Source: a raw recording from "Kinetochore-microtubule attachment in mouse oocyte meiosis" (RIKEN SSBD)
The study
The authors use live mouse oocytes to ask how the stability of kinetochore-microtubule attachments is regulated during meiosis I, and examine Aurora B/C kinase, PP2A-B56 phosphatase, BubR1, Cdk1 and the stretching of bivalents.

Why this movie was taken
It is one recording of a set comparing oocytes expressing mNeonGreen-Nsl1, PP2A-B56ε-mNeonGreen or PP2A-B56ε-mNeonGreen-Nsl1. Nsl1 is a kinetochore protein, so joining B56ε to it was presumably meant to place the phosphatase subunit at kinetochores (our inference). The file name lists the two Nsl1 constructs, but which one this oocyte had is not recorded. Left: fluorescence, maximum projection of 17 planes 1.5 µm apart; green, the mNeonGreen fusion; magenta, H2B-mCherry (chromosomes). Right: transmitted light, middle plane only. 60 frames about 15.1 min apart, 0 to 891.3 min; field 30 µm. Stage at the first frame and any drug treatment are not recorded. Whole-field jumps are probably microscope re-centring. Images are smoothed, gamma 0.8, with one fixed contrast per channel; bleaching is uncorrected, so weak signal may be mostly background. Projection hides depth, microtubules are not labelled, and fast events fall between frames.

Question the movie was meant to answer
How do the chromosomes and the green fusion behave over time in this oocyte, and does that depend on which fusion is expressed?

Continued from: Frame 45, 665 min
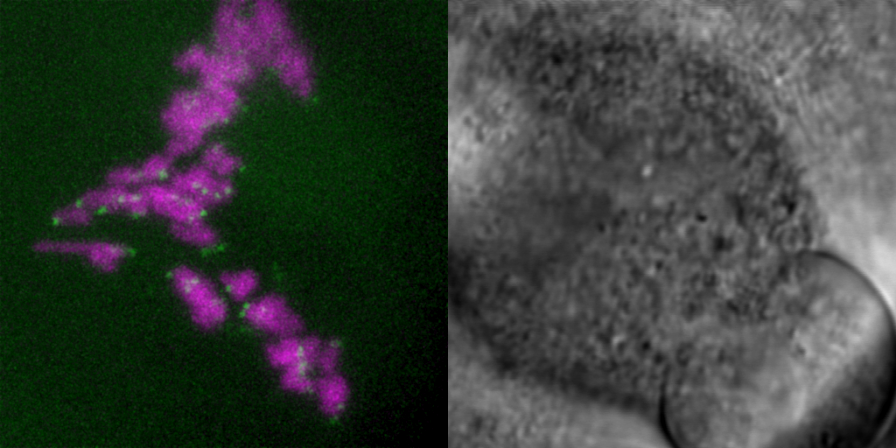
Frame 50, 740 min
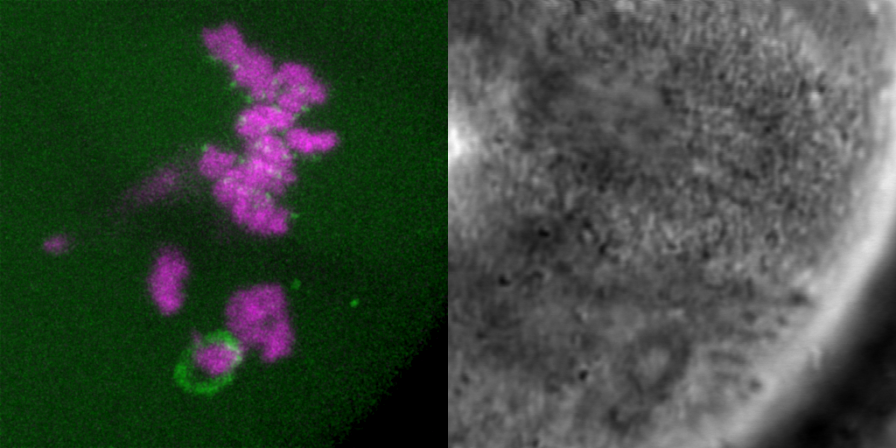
The oocyte remains in prometaphase II about 11.3–11.6 h after envelope breakdown, while the other chromosome set develops a new fusion-rich shell. By 680 min the fusion forms two diffuse arcs beside these chromosomes, and they brighten by 695 min. At 710 min it encircles a compact chromatin body, persisting as a roughly 4.5 µm ring. Transmitted light shows a round structure there at 740 min, so a membrane-bound vesicle or micronucleus is possible, but the chromatin has not visibly decondensed and protein aggregation remains an alternative.

Between 710 and 725 min puncta disappear from a neighbouring rod-shaped chromosome whose H2B stays sharp, and they are no longer distinct on the adjoining lump, so kinetochore release is likely there. A focus shift at the same time blurs the tapered chromatin and leaves its puncta unreadable. A punctum about 4 µm from chromatin favours a free aggregate, so not every off-chromosome punctum need be a kinetochore under pull.

The compartment also changes outline: the rounded protrusion that had overlapped part of this set through 695 min is absent at 710 min, and from 725 min no boundary is seen between the two sets. The protrusion may have been drawn back and the furrow may have regressed, but the same focus shift could hide both.

The meiosis II dyads stay condensed, with puncta, in an irregular column about 15 µm long; neither a stable plate nor anaphase II is evident. The construct remains unresolved.

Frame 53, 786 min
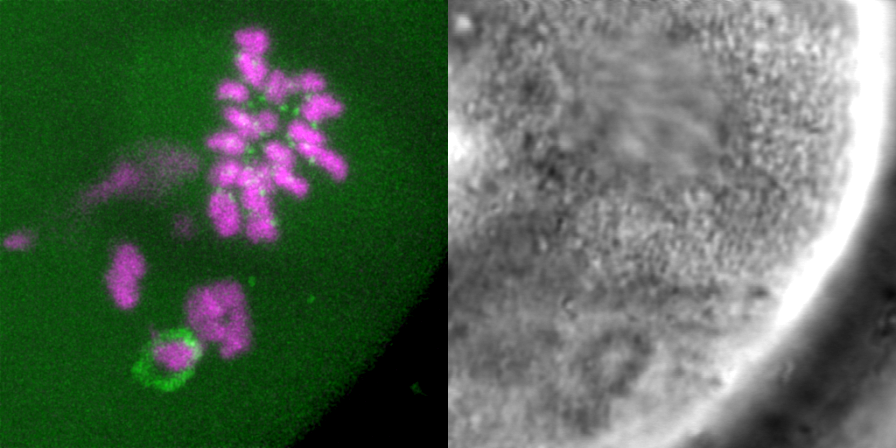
The oocyte is still holding unaligned dyads in prometaphase II, about 12.1–12.4 h after envelope breakdown, now on a spindle that transmitted light partly reveals. At 770 and 786 min a fibrous, granule-poor zone about 10 µm across, overlapping the dyads and extending to one side, probably contains microtubule bundles. Some dyads splay from the column at 755 min, pack closer at 770 min, then open at 786 min into roughly 18–20 short bodies across about 14 by 9 µm. This could be fluctuating alignment or rotation of the spindle. Many fusion puncta face the central gap, whereas anaphase II kinetochores should lead outward, so segregation is unlikely.

The dyads shift about 3 µm relative to the other chromosome set and cell edge, possibly by spindle migration. That set stays condensed, its fusion ring persisting around chromatin without decondensation. Free puncta keep their places beside it, consistent with stable aggregates. The construct remains unresolved.

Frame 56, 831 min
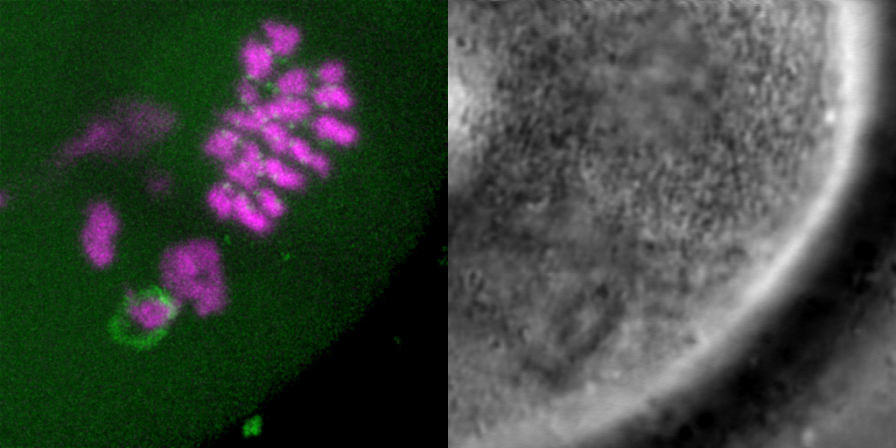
The oocyte is ordering its meiosis II dyads without forming a tight plate, about 12.9–13.1 h after envelope breakdown. At 801 min the central gap is still open; by 816 min dyads have closed it, and at 831 min most lie as nearly parallel rods, crosswise to the group's long axis. This would follow if a bipolar spindle were pulling sister kinetochores along a shared axis. The group still spans roughly 14 by 9 µm in two or three staggered levels, and a similar alignment at 634 min did not last, so stable metaphase II is not established. No separating sets suggest anaphase II.

The group turns by about 10–15° and shifts about 3 µm toward the cell edge, while the other chromosome set keeps its internal orientation. This favours spindle rotation and migration toward the cortex, although a changing tilt could contribute.

Kinetochore puncta persist. They look dimmer than at 786 min only because that image was brighter in every channel, so there is no sign of release. The fusion ring also persists around condensed chromatin; the construct remains unresolved.

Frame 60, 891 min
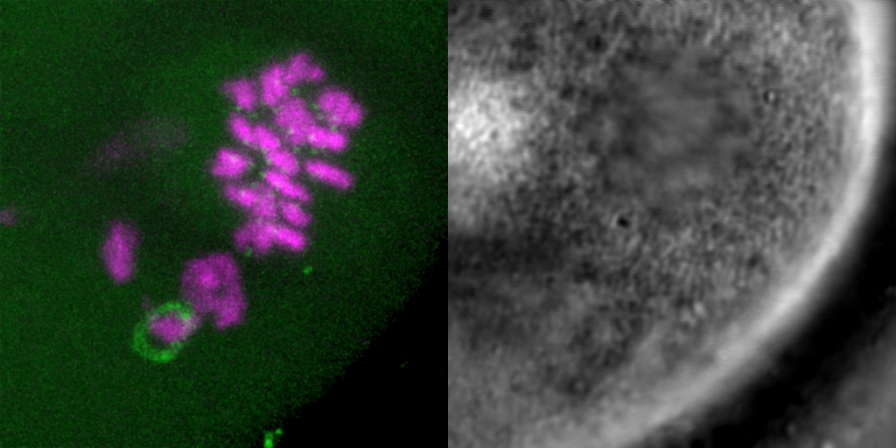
The oocyte is keeping its meiosis II dyads roughly parallel on a spindle, about 13.8-14.1 h after envelope breakdown. Many rods still lie crosswise through 891 min, about an hour after this order appeared, so it lasts longer than the alignment at 634 min. Two dyads protruding from one end draw closer to the group by 891 min, but some overlap in a clump and the array stays about 13 by 9 µm, without a tight plate. In transmitted light a fibrous, granule-poor zone about 10 µm across, clearest at 846 min, strengthens the spindle reading. The rotation and cortical shift do not clearly continue.

Wild-type mouse oocytes normally arrest with aligned chromosomes at metaphase II; arrest is plausible here, but alignment remains incomplete. No anaphase II is seen.

Kinetochore puncta remain visible, and the fusion ring still encloses condensed chromatin. This oocyte retained the fusion at kinetochores while achieving biorientation and homologue separation; without a matched comparison or attachment assay, its construct and any phosphatase effect remain unresolved.

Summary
In meiosis I, kinetochores must capture microtubules from opposite poles before homologues separate. This oocyte began in prophase I with the fusion at probable chromocentres, and its nuclear envelope broke down between 45 and 60 min. Chromatin resolved into bivalents, which spread into a belt-like ring by 196 min with many kinetochores facing inward, probably toward an unlabelled microtubule mass. Kinetochore puncta strengthened from about 121 to 272 min while the diffuse signal faded. From about 257 min bivalents became rods with opposed fusion puncta, and by 332 min most were bioriented, including a formerly C-shaped one, which suggests attachment correction. Puncta stayed about 3–4.5 µm apart, without marked further stretching or a tight plate, although spindle tilt may affect both readings. Homologues separated between 468 and 483 min, a cleft appeared by 529 min, and one set compacted by 544 min. That set reopened as dyads by 589 min. Its alignment at 634 min was lost by 665 min; more lasting order appeared at 831 min and persisted to 891 min, without a tight plate or anaphase II.

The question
The movie answers this partly. It shows the fusion building up on kinetochores in prometaphase I, staying on bioriented bivalents (287–468 min), weakening sharply as homologues separate (483–544 min) and returning on meiosis II dyads (589–891 min). The anaphase weakening is not just depth: by 514–529 min H2B is brighter than before anaphase while puncta remain weak, and three other oocytes of the set also lose punctate signal at that stage. Gradual biorientation (196–332 min), including straightening of the C-shaped bivalent, argues against all attachments being locked early, but attachment stability was not measured. Anaphase came 6.8–7.3 h after envelope breakdown here, about 6.3–7 h in two others, and only 4.3–4.8 h in a fourth, with two bivalents still off its main group. That spread could reflect the construct, but none is identified, so dependence on the fusion cannot be judged. Identified, matched oocytes and a cold-stable microtubule assay would be needed.

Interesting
1. The fusion forms arcs by 680 min and a ring of about 4.5 µm around condensed chromatin in the non-dyad set by 710 min, lasting to 891 min; puncta vanish from a neighbouring chromosome by 725 min. Two other oocytes also form bright bodies near separated chromosomes after anaphase I, one becoming ring-like around chromatin. It could be a micronucleus-like envelope or protein aggregation. The ring is certain, its nature is not; lamin staining and electron microscopy would test this.

2. The first division may have been unusually large or incomplete. A boundary separates the two sets at 604 min, a rounded protrusion present through 695 min is absent at 710 min, and at 891 min both sets overlie what looks like the same granular cytoplasm. A large polar body, furrow regression or a shift in the imaged plane could explain it. Confidence is low; a membrane marker with whole-cell stacks would distinguish these.

3. Meiosis II dyads lose alignment after 634 min, then regain parallel order. Other oocytes of the set also hold open or irregular meiosis II groups with inward-facing puncta, so this may be common here. Unstable attachments, an abnormal spindle or changing tilt are possible. Confidence is moderate that order fluctuates, low on cause; tubulin imaging and 3D kinetochore tracking, compared with control oocytes, would help.

